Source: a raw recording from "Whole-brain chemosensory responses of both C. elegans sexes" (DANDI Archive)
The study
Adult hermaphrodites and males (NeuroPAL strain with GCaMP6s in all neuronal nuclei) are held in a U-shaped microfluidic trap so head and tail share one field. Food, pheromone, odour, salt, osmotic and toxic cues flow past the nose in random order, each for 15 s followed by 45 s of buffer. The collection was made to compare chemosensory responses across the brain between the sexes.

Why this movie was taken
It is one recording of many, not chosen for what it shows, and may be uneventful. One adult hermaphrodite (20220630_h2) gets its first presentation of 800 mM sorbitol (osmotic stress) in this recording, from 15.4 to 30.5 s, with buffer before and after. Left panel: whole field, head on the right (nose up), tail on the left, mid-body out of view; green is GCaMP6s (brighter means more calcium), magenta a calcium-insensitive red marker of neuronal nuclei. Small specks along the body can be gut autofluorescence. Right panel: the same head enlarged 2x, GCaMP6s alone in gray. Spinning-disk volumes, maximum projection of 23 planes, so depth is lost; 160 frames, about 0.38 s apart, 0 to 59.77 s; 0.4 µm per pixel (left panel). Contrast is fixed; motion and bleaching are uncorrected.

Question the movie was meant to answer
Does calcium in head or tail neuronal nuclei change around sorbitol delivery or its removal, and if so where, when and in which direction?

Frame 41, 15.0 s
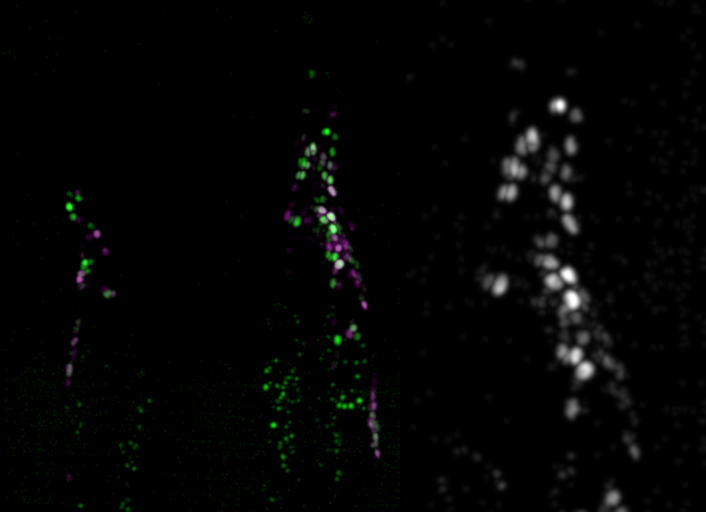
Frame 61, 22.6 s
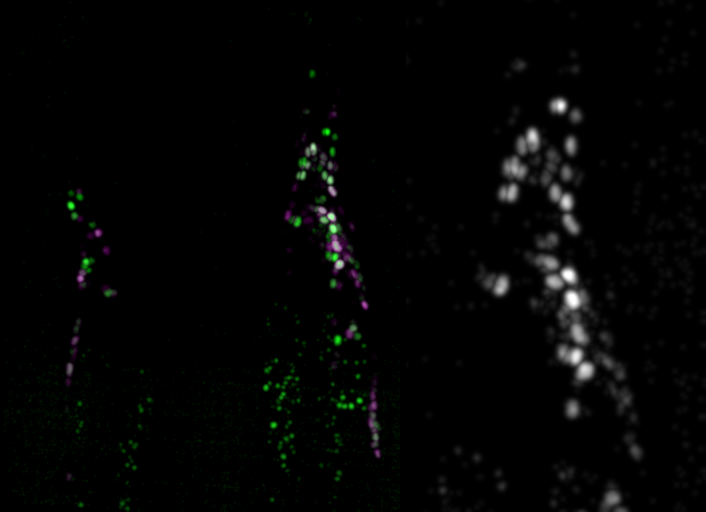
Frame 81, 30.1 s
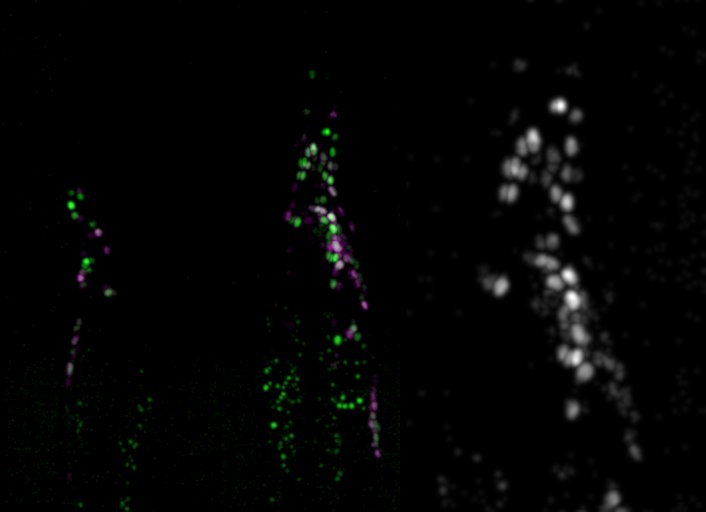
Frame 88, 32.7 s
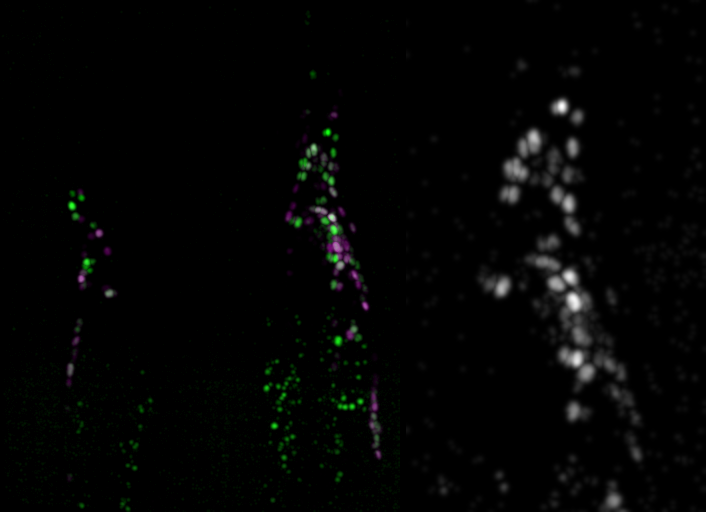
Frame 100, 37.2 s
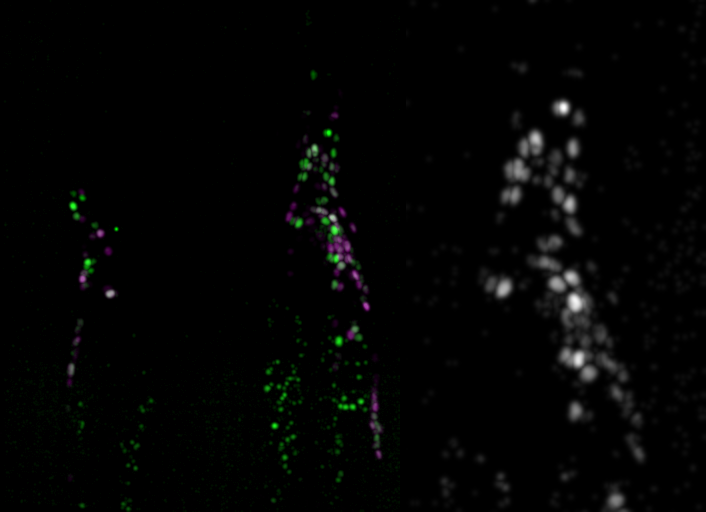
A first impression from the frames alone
One neuron, or an overlapping pair, holds high calcium through sorbitol delivery and falls on removal. Seen: it is dim at 16.2 s, half-way up by 18.8 s, about five times its earlier level by 21-22.6 s, still up at 30.8 s, half down near 33 s, and close to its dim neighbours by about 36 s. It does not rise when the network state recurs at 56-59.8 s. Known: ASH gives strong calcium responses to rising osmolarity. Inference: the plateau tracks the stimulus and is separable from the spontaneous command-like state, so this is a primary osmosensor or a cell closely following one. The near-absent adaptation over about 12 s is worth noting. There is only one trial.

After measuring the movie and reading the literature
One worm's head neuron follows a sorbitol pulse
In one of four worms given strong sorbitol, one spot in the head the size of a single nerve-cell nucleus grew about seven times brighter in calcium signal about a second after the sorbitol valve opened, stayed bright, and faded once it closed; whether sorbitol caused this, and which cell it is, was not tested.

The tests that would settle this claim are missing or unfavourable, so they come first. Later sorbitol trials in the same worm and the NeuroPAL colours were not available. Three other sorbitol animals do not show an equally strong response (0 of 3). The male has a candidate at another position that falls too early.

What is seen is nevertheless clear. In this hermaphrodite one nucleus-sized spot behind the nerve-ring gap rose 6.8-fold, leaving baseline at 16.3 s (valve 15.4 s), held its level from 22 to 29.5 s, and half-fell at 32.7 s (valve 30.5 s). It is 1 of 356 nuclei in six movies to pass a strict box test, whose limits I set after seeing it. Circularly shifting this movie's traces never reproduced the hit (0 of 131). Other neurons entered an active state at about 7 s, and the spot stayed silent until sorbitol came. The reader's second argument, no rise at 56-60 s, rests on four seconds and is weak.

Several measurements weaken the reading. The marker supposed to ignore calcium doubled at this spot, leaving a 3.4-fold ratio change; it follows green in most active nuclei, so it cannot serve as a clean control. Eleven of 40 nuclei in this head, the target included, brightened by more than 5% during sorbitol, and the head drifted 0.6 um as the spot faded. A weak-odour animal has a smaller pulse with the same 3.0 s onset lag, so switching of the flow is not ruled out.

Could processing have made it? Maximum projection could merge two nuclei, or hide responders in the other animals. It could also swap in a nucleus from another depth, but none of ten neighbours within 45 px brightens comparably. There is no averaging over trials, and no duplicated or saturated frames at the spot. The one-minute excerpt removes the later trials, which is the main limit.

Cause and mechanism are inference. I give about 75% to a sorbitol-evoked response in this animal, and rather less than half of that to ASH. 'Primary osmosensor' is not shown. Nearest known work is ASH under glycerol pulses, with an ON peak, plateau and OFF peak (PMC6062085; also PMC5138595). What remains new is only a flat plateau with no OFF peak in one unidentified nucleus, which slow nuclear GCaMP6s might itself produce. The source paper could not be read and probably plots sorbitol responses by cell class.

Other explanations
1. Spontaneous or state-dependent activity coinciding with the pulse, including an interneuron recruited about 9 s into the network state. For: one trial, 0 of 3 repeats, a similar-timed weaker pulse under odour, the state decaying from about 25 s. Against: 0 of 131 shifts; target at plateau while the best state nucleus decays. About 17%.
2. Response to valve switching, flow or pressure rather than osmolarity. For: the weak-odour pulse has the same 3.0 s onset lag. Against: 0 of 2 odour movies pass the strict test and that nucleus lies elsewhere. Not separable here, as no buffer-to-buffer switch was available. About 6%.
3. Motion, focus or tissue shrinkage. For: magenta doubles, mild brightening in 11 of 40 nuclei, drift at 30-34 s. Against: 3.4-fold ratio, and no neighbour within 45 px brightens comparably. About 2%.
4. A superposed left/right pair: about 25%, compatible with the main explanation.

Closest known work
Nearest: PMC6062085 (passages opened): ASH calcium during a square pulse of 1 M glycerol in a microfluidic device: ON peak, decay to a plateau until withdrawal, OFF peak. Same: square hyperosmotic pulse to the nose, activity throughout. Differs: glycerol, FRET TN-XL, identified cell, ON decay and OFF peak. What is left as new: only a flat plateau without an OFF peak in one unidentified nucleus, under sorbitol, with nuclear GCaMP6s.
PMC5138595 (passages opened): ASH, 30 s of 1 M glycerol, described as biphasic ON/OFF; same differences.
PMC10050701 (passages opened): ASH, ADL, RIM, RIC, AIY calcium to 0.88 Osm glycerol; other sensory neurons implicated by behaviour. Similar osmolarity; trace figures not viewable.
PMC5399755 (passages opened): URX calcium and slow avoidance of mild upshift; a different process.
PMC544906 (Hilliard 2005): not in the open collection.

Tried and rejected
- Magenta as a motion control: rejected, it covaries with green in most active nuclei; a constant bleed-through factor does not fit (slopes about 0.4 to 13); cause left open.
- Half-maximum pulse timing as a significance test: too permissive; replaced by shifted windows and circular shifts.
- Equivalent cell in other movies by drift-corrected box regression: finds the main cell (partial R2 0.92), none equally strong elsewhere. The same regression flags ten spots in the main head, so mild stimulus-period brightening is not unique to the target.
- Resolving a pair by NMF: one component only.

